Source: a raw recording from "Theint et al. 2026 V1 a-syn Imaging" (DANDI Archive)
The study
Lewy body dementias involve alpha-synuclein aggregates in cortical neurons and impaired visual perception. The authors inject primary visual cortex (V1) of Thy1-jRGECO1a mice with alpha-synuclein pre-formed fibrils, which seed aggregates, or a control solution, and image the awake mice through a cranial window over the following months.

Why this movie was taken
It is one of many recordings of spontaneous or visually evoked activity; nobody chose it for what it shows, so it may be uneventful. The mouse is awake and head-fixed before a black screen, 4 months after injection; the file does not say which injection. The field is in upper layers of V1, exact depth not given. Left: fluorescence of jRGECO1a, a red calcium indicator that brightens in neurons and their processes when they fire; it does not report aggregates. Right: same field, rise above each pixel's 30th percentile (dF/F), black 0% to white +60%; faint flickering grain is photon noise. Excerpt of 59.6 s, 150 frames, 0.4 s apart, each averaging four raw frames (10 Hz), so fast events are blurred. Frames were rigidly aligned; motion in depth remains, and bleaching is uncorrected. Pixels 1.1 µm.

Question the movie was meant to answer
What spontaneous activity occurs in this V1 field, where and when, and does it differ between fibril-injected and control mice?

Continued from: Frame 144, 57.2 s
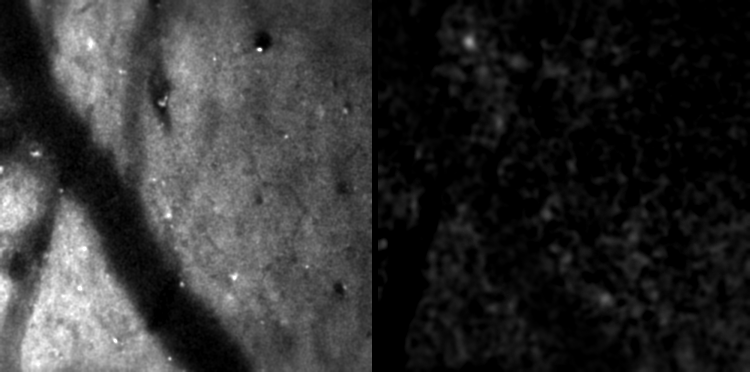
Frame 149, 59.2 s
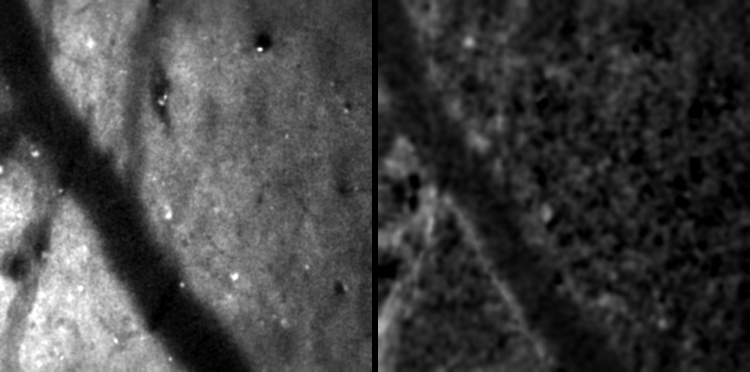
V1's fine processes fall to their quietest at 57.6 s, then regain a weak signal step by step to 59.2 s, without the abrupt jump seen at 22.0 and 55.6 s. The strongest rise follows vessels, not neurons. Both margins of the wedge, along the large vessel and the side branch, brighten progressively from 58.4 s, and the indicator-free lumens rise too. A depth shift is the likeliest cause, because specks near the junction change and dark patches appear beside them. The side branch could also be narrowing after the darkening I noted from 56.4 s, but its diameter has not clearly changed.

Weak shared input may add to the neuropil rise, but no soma or dendrite gives a convincing transient; the brightest spot, near the large vessel, overlies a speck.

The excerpt thus ends in probable tissue movement. Its best evidence of firing remains the staggered local sequence at 37.6–40.8 s, and one recording of unknown treatment cannot show an effect of fibrils.

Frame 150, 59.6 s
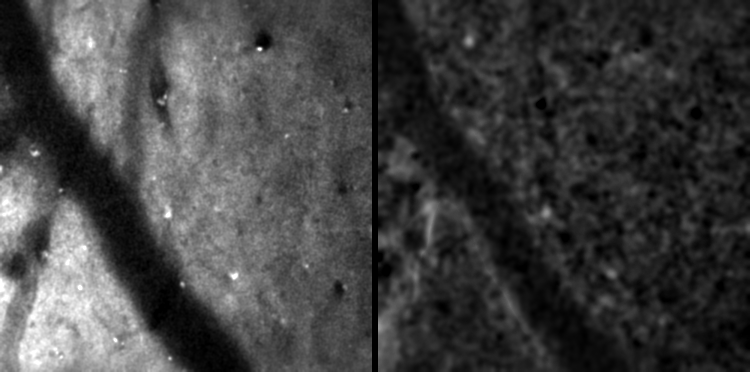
V1 stays quiet in this last frame, and the vessel-linked signal I noted at 59.2 s is already receding. Both margins of the wedge dim within 0.4 s, leaving a short streak near the junction and a fainter line along the large vessel, while the dark patches beside the junction shrink. Vessel diameter does not visibly change, and a change in vascular tone would usually reverse more slowly, so tissue settling back after a shift is more likely than narrowing of the side branch.

As those edges fade, the neuropil far from the large vessel becomes slightly and more evenly raised. Weak input to fine processes could do this, but the change is little more than noise and may be part of the same shift. A faint short streak at the field's far border could be a dendrite, though one frame cannot show a transient. The brightest compact spots still overlie persistent specks, so no soma is convincingly firing as the excerpt ends.

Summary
In upper-layer V1, dendrites and axons form a dense neuropil. Firing admits calcium, which brightens jRGECO1a until pumps clear it. This network was mostly quiet, with sparse local transients and occasional weak shared neuropil rises. Three structures fired repeatedly. A patch about 12 µm across beside the round vessel was active at 0.0–0.4, 1.6, 14.8, 37.6–39.2 and 49.6 s; at 14.8 s thin, winding processes brightened with it. A structure about 11 µm across in the broad tissue fired briefly at 32.4 s and for about two seconds from 38.8 s. A third, cut off by the field's border, rose at 35.6 s and more strongly at 44.8–46.0 s. The clearest episode was 37.6–40.8 s, when the first two fired in turn while neuropil stayed raised. Neuropil rose across the field at 22.0, 25.2 and 55.6–56.4 s by about 14, 10 and 18%, but the indicator-free vessel lumen rose too, most at 56.0 s, so movement or out-of-plane light contributed. The last seconds were probably dominated by movement. No soma was identified with confidence.

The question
This movie answers partly. Spontaneous activity here is sparse: transients of 35–75% in a few cell-sized structures, all on the broad side of the large vessel, each lasting from under one to about two seconds. They occurred both with a raised neuropil (37.6–40.8 s) and without one (49.6 s). Brief field-wide neuropil rises at 22.0–23.2, 24.8–25.6 and 55.6–56.8 s may reflect shared input, but their size cannot be separated from movement here. Frames such as 30.8 and 48.8 s show only weak or patchy signal, which movement could explain. Whether fibrils change activity is not answered at all: one mouse of unknown treatment, under a minute, without a control or aggregate label, cannot show it.

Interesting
1. The structure beside the round vessel fired at the same place, to within about 2 µm, in at least four separate episodes, and the one in the broad tissue in two. They could be small somata or thick apical dendrites whose tufts spread in this plane; the processes at 14.8 s suit the second. I am confident that they recur, less so about their identity. A z-stack and faster imaging would test it.

2. Neuropil rose abruptly at 22.0 s and took about a second to halve, much longer than the 0.11–0.18 s half-decay measured in V1 neurons of such mice (PMC6181368). Prolonged shared input during arousal could cause this, or movement. Confidence is low, because the lumen rose and fell too. In V1, even calcium-insensitive GFP brightens by about 1% when mice start to run (PMC12119086). Pupil and running measurements, with a calcium-insensitive fluorophore as a control, would separate the two.

3. The side branch and its neighbouring small vessel darkened from 56.4 s, after the neuropil rise, and the wedge's vessel margins then brightened until 59.2 s. This could be dilation followed by recovery, but no lasting change in diameter was measurable, so displacement is likelier. Confidence in a vascular response is low. Labelling plasma and measuring diameter across many such events, with depth tracked, would test it.

